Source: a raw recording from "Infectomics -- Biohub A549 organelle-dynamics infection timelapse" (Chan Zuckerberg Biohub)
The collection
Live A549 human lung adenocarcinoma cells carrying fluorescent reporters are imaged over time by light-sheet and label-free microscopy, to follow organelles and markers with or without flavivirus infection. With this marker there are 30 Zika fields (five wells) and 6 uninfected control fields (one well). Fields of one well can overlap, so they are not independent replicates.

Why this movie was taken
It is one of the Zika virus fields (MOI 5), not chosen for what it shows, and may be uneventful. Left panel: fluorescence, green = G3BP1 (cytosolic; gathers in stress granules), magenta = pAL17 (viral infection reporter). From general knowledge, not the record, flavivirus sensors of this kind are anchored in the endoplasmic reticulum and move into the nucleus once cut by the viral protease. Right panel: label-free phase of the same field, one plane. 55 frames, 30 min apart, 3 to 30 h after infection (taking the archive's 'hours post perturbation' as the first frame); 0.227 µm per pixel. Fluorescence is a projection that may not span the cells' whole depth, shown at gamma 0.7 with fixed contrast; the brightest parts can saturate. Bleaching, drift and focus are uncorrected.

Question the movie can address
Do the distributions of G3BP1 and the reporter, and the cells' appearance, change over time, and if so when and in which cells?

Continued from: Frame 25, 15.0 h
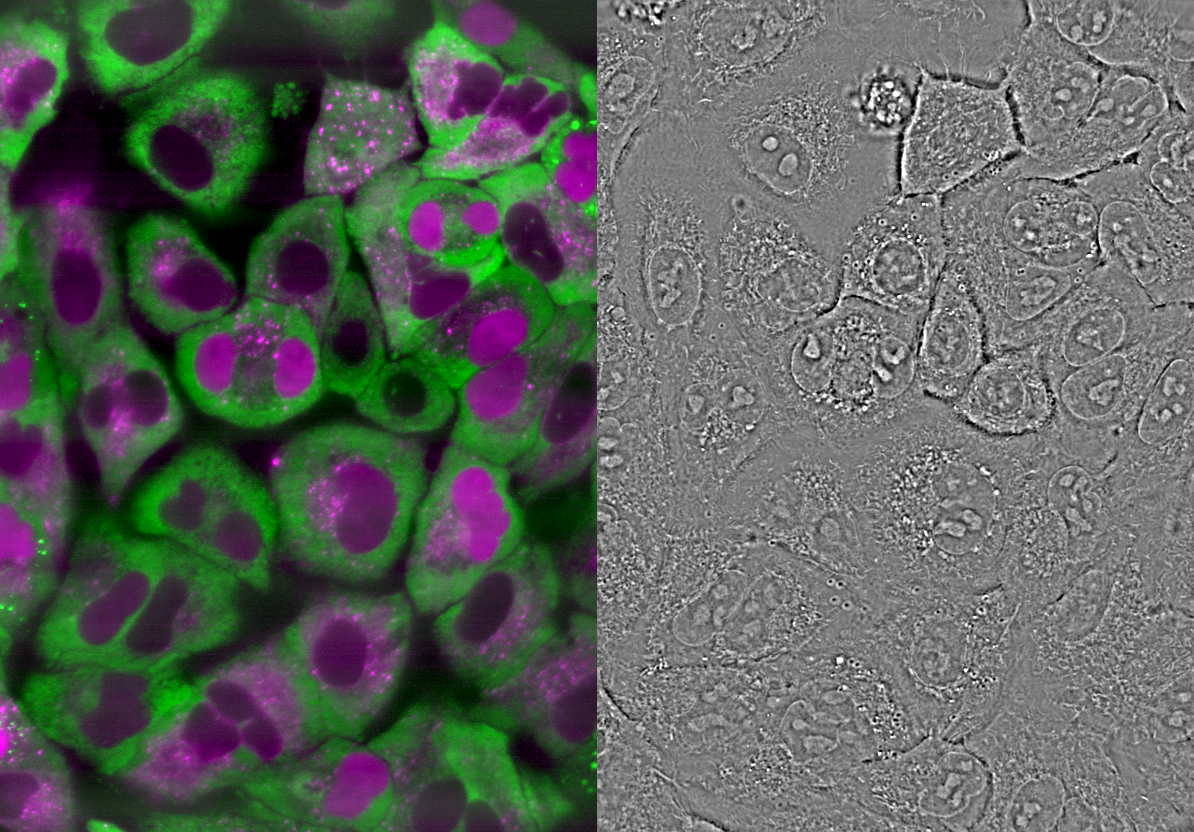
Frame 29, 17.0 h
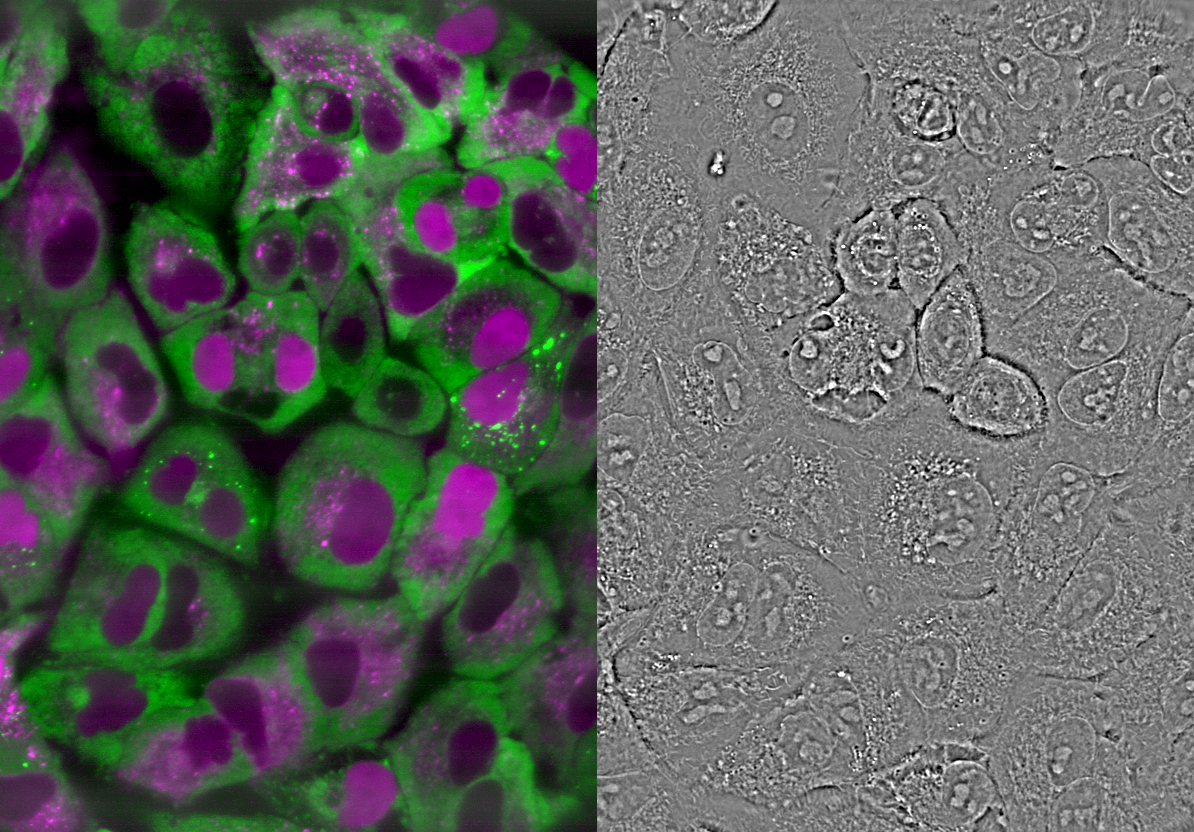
Stress granules now form abruptly in individual cells. One right-hand cell with a pAL17-bright nucleus goes from smooth G3BP1 at 15.5 h to many coarse granules at 16.0 h, still present at 17.0 h. The flat binucleate cell below the centre, which is the upper daughter of the 3.5 h division, follows at 16.5 h. Granules thin out in one left-edge cell but persist in the other. Cells are probably crossing a translational-stress threshold independently; neither culture-wide stress nor protease activity alone explains this, as the lobed-nucleus cell stays granule-free despite its very bright nucleus. Viral RNA activating PKR is a plausible trigger, untested here.

That daughter's sister, at lower left, has a different change: a round, G3BP1-rich body sits in a notch of its nucleus, growing clearer without any granules.

Division continues. The large rounded cell had produced daughters by 15.5 h, confirming mitosis; a smaller neighbour rounds at 16.0 h and splits by 16.5 h. The smooth round body beside the 15.5 h daughters shows a nucleus-like area by 16.0 h, so it may be a third daughter or an enclosed cell.

Sharp-edged spaces excluding both reporters, probably vacuoles, enlarge in the larger binucleate cell from 15.5 h. Zika can swell ER-derived vacuoles [PMC6971992], but this cell was already vesicle-rich.

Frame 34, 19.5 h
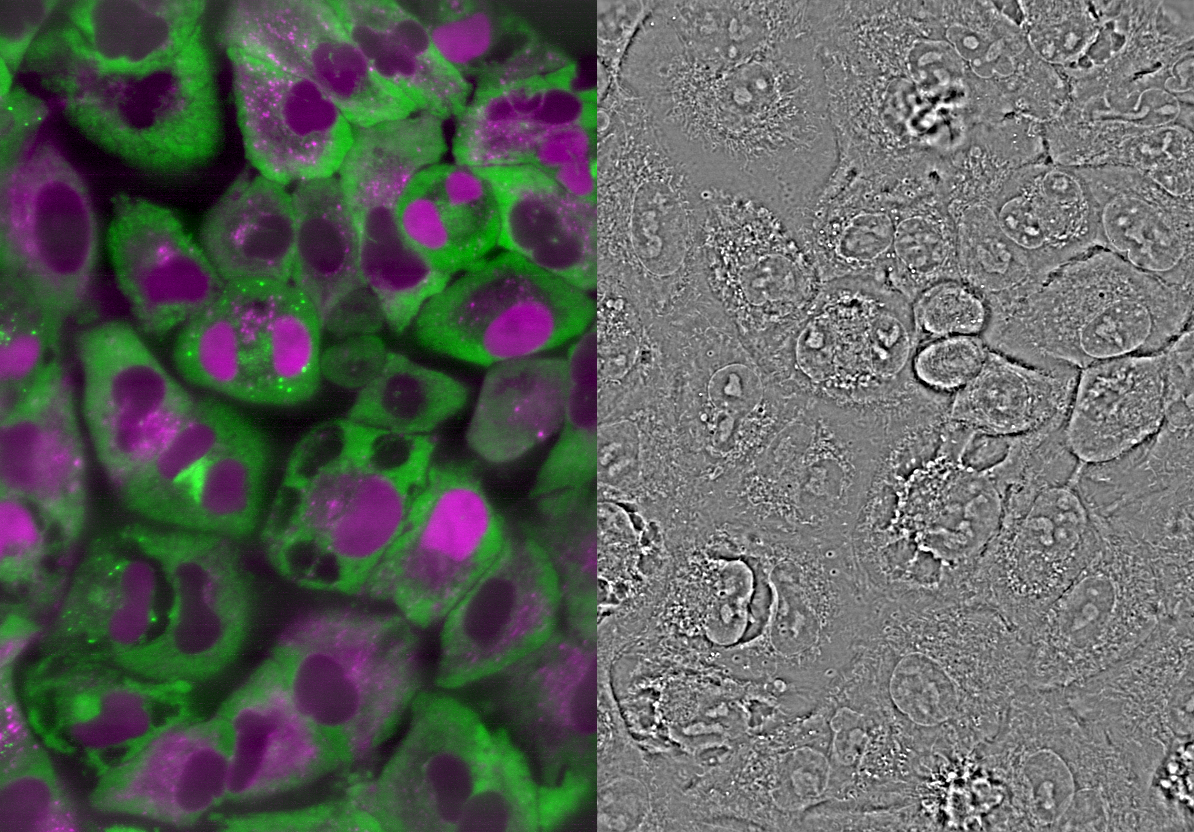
Three changes now spread through the sheet: vacuoles, G3BP1-rich bodies beside the nucleus, and the first clear death. Spaces open at 18.5 h around the left nucleus of two closely apposed cells, then at 19.0 h in the large single-nucleus cell, pAL17-positive in its nucleus, and in the lower-left sister; in phase they also ring the bright nucleus of a top-right cell. Small spaces appear first and then merge. The larger binucleate cell's space had shrunk away by 18.5 h, so vacuoles can resolve.

Both sisters of the 3.5 h division now carry dense G3BP1 next to their nuclei, and the larger binucleate cell gains a softer patch between its nuclei at 19.0 h. These are probably viral replication compartments: Zika replication membranes cluster on one side of the nucleus in A549 cells [PMC13288479], and G3BP1 is found in them [PMC6613768]. No viral marker tests this here.

Stress granules form at the larger binucleate cell's periphery at 19.5 h, while the right-hand cell's dissolved by 18.0 h; that cell is now rounded, probably entering mitosis. A small, spindle-shaped, pAL17-poor cell divides by 19.5 h. The lower-edge cell, pAL17-positive since 11 h, collapses into a blebbing body, and the round enclosed cell near the top breaks up.

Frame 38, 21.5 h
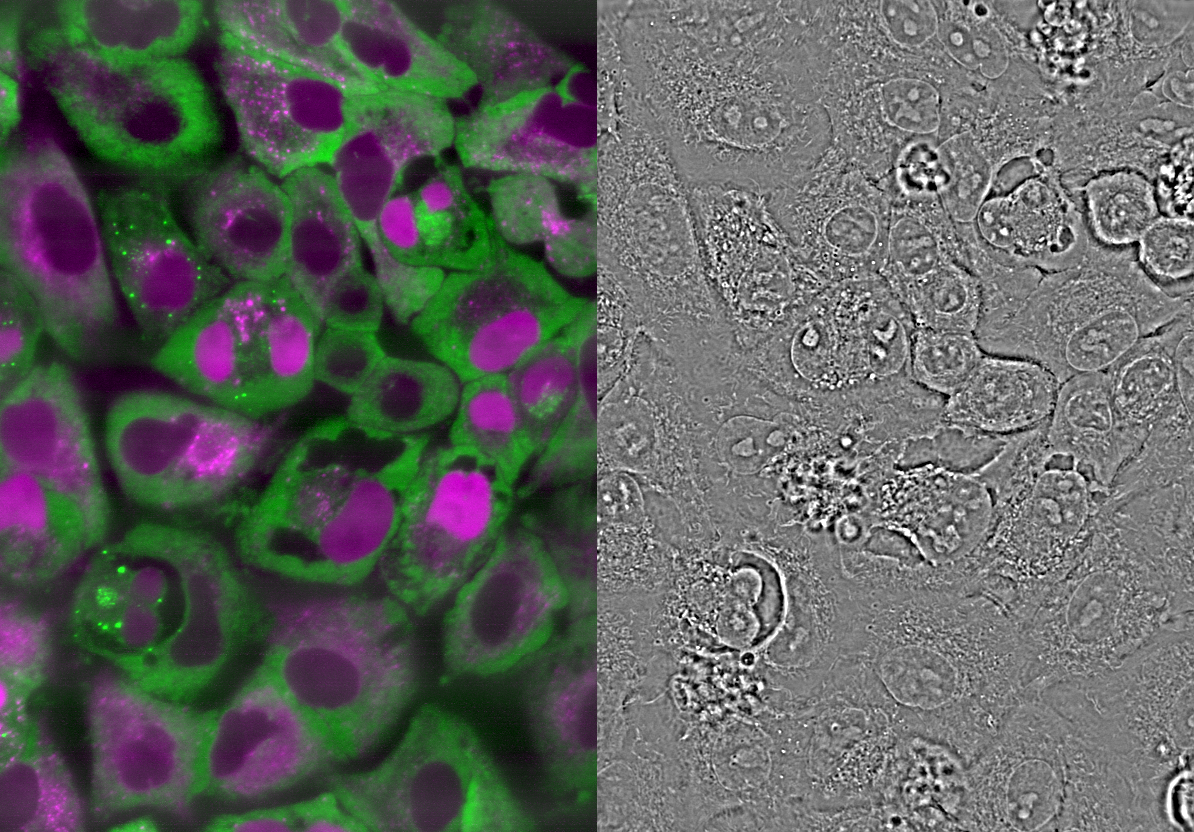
Cell death now enters the sheet abruptly, while other cells still divide. The two sisters of the 3.5 h division die together: the flat binucleate one is intact at 20.0 h with its dense G3BP1 patch, the vacuolated lower-left one disperses its G3BP1 body into granules at 20.0 h, and both are blebbing bodies by 20.5 h. Shared inheritance could explain the timing, though one pair proves little. The right-edge cell that carried granules from 13 h is a blebbing body by 21.0 h, and the vacuolated top-right cell with a pAL17-bright nucleus follows at 21.5 h. Such blebbing fits apoptosis, but the pathway is untested.

The right-hand cell that formed coarse granules divides by 20.5 h, and both daughters have pAL17-positive nuclei, so reporter activation does not block mitosis; one soon shows granular G3BP1 beside its nucleus. Another upper-right cell divides by 21.5 h.

Vacuoles merge in the large single-nucleus cell, open in the small binucleate cell from 20.5 h, and begin beside the lobed nucleus by 21.5 h. A droplet-rich cell at left forms granules from 20.5 h. In the apposed pair, granules lie only in the left cell, inside its crescent-shaped space. The two were separate neighbours from the start, so vacuolation of one is simpler than engulfment.

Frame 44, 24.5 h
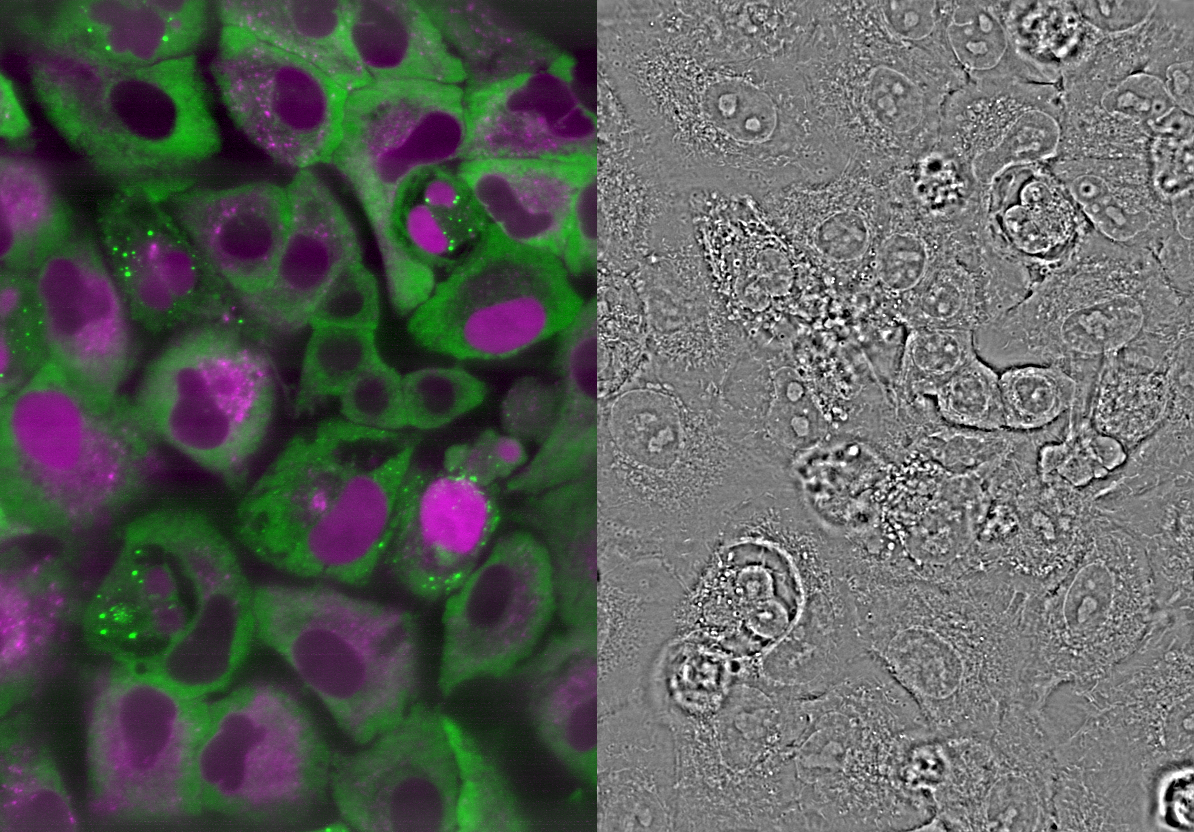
Stress granules now accompany several deaths, but they do not predict death on their own. The larger binucleate cell, with pAL17-bright nuclei and a few peripheral granules at 21.5 h, is broken into G3BP1-containing blebs with clumped reporter by 22.0 h. At right, both daughters of the 20.5 h division carry granular G3BP1; one has many granules at 22.0 h and is a blebbing body by 24.5 h, when its sister has rounded and faded. The droplet-rich cell, however, has carried granules since 20.5 h and survives.

The lobed-nucleus cell, long pAL17-bright without granules, is ringed by spaces at 22–23.5 h and forms granules by 24.0 h as those spaces collapse, so reporter and granules can be hours apart. The large single-nucleus cell's vacuoles shrink as small granules appear, again showing that vacuolation can reverse. In the small binucleate cell, spaces at opposite sides merge into a ring around the compacted cell body by 23.5 h; the G3BP1 patch between its nuclei disperses and granules appear. This sequence favours merging vacuoles over engulfment.

A small pAL17-poor cell rounds at 22.0 h and divides by 22.5 h, so proliferation continues beside these deaths.

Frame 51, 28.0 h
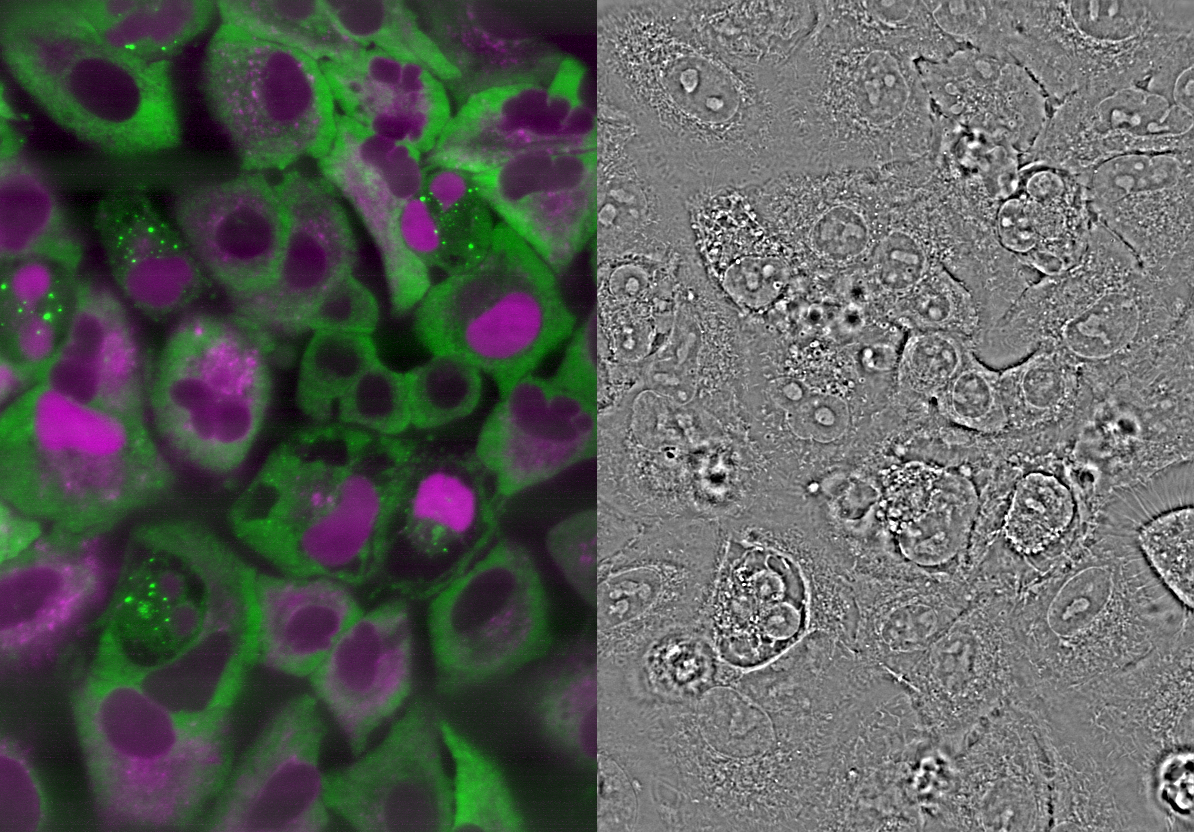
Mitosis and stress continue side by side. A tailed upper-right cell loses its nuclear outline at 25.5 h and divides by 26.0 h, and another right-hand cell rounds at 26.5 h and divides by 27.0 h; daughters of both have multilobed nuclei. This need not be a Zika effect: the 11.5 h division here also gave lobed nuclei, and uninfected A549 cells in the same experiment show lobed nuclei for hours after dividing, so it probably reflects how these cells reassemble nuclei. Zika does disturb mitosis in neural progenitors [PMC5180086]. A lower-centre cell rounds at 25.0 h, splits by 25.5 h and re-spreads with apparently ordinary nuclei.

The granule-bearing, pAL17-bright lobed-nucleus cell, which had spread again at 25.0–25.5 h, contracts from 26.0 h as spaces reopen around it, perhaps heading toward death; a G3BP1 patch now lies against its nucleus. Vacuole-like spaces also reopen in the large single-nucleus cell beside it.

The droplet-rich cell keeps its granules, and a left-edge cell with two small pAL17-bright nuclei holds them too, so translational stress is sustained in several cells. The small binucleate cell also keeps granules, with both nuclei intact; its ring of space narrows, reopens and closes again by 28.0 h, so it is not simply shrinking.

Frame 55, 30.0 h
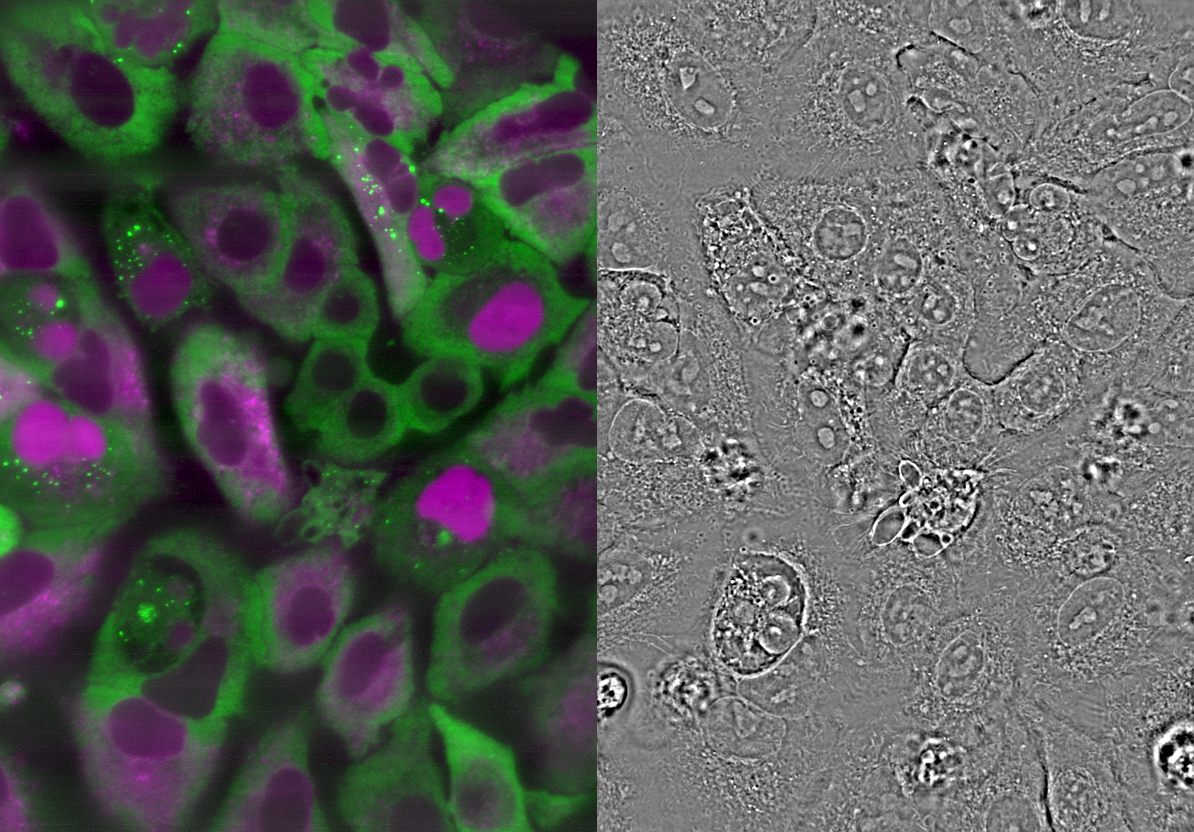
Neighbouring pAL17-positive cells now take opposite paths. The large single-nucleus cell keeps its vacuoles through 29.0 h, contracts with many peripheral G3BP1 granules at 29.5 h as its nuclear pAL17 fades, and is a blebbing, vesicle-ringed remnant by 30.0 h. Membrane rupture probably released the reporter, though the death pathway is unknown. Beside it, the lobed-nucleus cell closes its surrounding spaces by 29.5 h and spreads again, its nucleus still bright, so my suggestion that it was heading toward death now looks premature.

Stress granules appear in the left-hand cell with a very bright nucleus from 28.5 h and persist. They also appear in an elongated cell at 29.5 h and fill it by 30.0 h, probably one of the 26.0 h daughters with multilobed nuclei, although pAL17 is not concentrated in its nucleus. The small binucleate cell still holds granules as its space reopens at 29.5 h and closes again by 30.0 h.

By 30 h the sheet remains mixed: reporter activation, translational stress and death overlap, but occur separately too. Two uninfected fields from this experiment stay confluent and show none of this progression, which links it to the infected condition, but no viral marker identifies which of these cells are infected.

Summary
These A549 cells show how translational control, a viral-protease reporter and survival vary from cell to cell after Zika exposure. G3BP1 condenses into stress granules when translation stalls; pAL17 probably enters nuclei once viral protease cuts it.

From 3 to 9 h, G3BP1 stayed diffuse and pAL17 mostly cytoplasmic, while cells divided. Nuclear pAL17 became plausible in a few cells at 9–11 h and clear in about four in ten measurable nuclei by 15 h. Granules appeared around 11–12.5 h, as brief pulses in some cells and for many hours in edge cells and, from 20.5 h, the droplet-rich cell. G3BP1-rich bodies formed beside several nuclei, notably from 16–19 h. Sharp-edged spaces opened from 15.5 h, more widely from 18.5 h, and sometimes closed again. One early pAL17-positive cell collapsed at 19.5 h, and a wave of blebbing deaths followed from 20.5 h. Division continued to at least 27 h, including in a pAL17-positive cell. At 30 h, dying, stressed and apparently healthy cells lay side by side.

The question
Yes, for when and in which cells; partly for why. Compared with 3.0 and 7.5 h, the 15.0 h frame shows strong nuclear pAL17 in both binucleate cells and the lobed-nucleus cell, but not in many neighbours. The 21.5 h frame shows granules, spaces and blebbing bodies; at 30.0 h, the vacuolated cell beside the bright lobed-nucleus cell is a remnant. The lobed nucleus rose from about 0.8 to 3 times its cytoplasm by 15 h and about 6 by 30 h. Two uninfected fields keep the typical nucleus below its cytoplasm throughout and lack the granules, nucleus-side G3BP1 bodies and wave of deaths, whereas a Zika field from another well shows all of these. This ties the changes to infection, though the two control fields share one well. Multilobed nuclei after division occur in an uninfected field too. pAL17 cleavage was not tested directly, brightness also shifts with imaging steps at 8.5 and 17.5 h, and low nuclear signal does not prove a cell uninfected.

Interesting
The reporter and granule responses separate. The lobed-nucleus cell was pAL17-bright for hours before granules appeared by 24 h, whereas the small compact cell pulsed granules at 12.5 h without nuclear pAL17. Infected cells may suppress granules, as Zika can [PMC6613768], or cross a stress threshold independently. The timing difference is fairly certain, its cause is not. Single-cell tracking with viral RNA, phospho-eIF2α and PKR inhibition would test this.

The two daughters of the 3.5 h division each built a dense G3BP1 body beside the nucleus and died in the same half-hour, by 20.5 h. The bodies are probably replication compartments, which cluster on one side of the nucleus in Zika-infected A549 cells [PMC13288479] and contain G3BP1 [PMC6613768]; I am moderately confident. Staining for double-stranded RNA would test it, and more sister pairs would show whether death timing is inherited.

The small, pAL17-poor cells descended from an adjoining pair already present at 3 h stay mostly granule-free and alive to 30 h. They may resist infection, escape it, or express too little reporter; this is speculative. Viral antigen and total-reporter measurements would separate these possibilities.

Ring-shaped spaces around compacted cells open and close repeatedly. They grow by merging small vacuoles, so vacuolation is likelier than cell-in-cell engulfment; three-dimensional imaging with membrane and ER markers would decide.

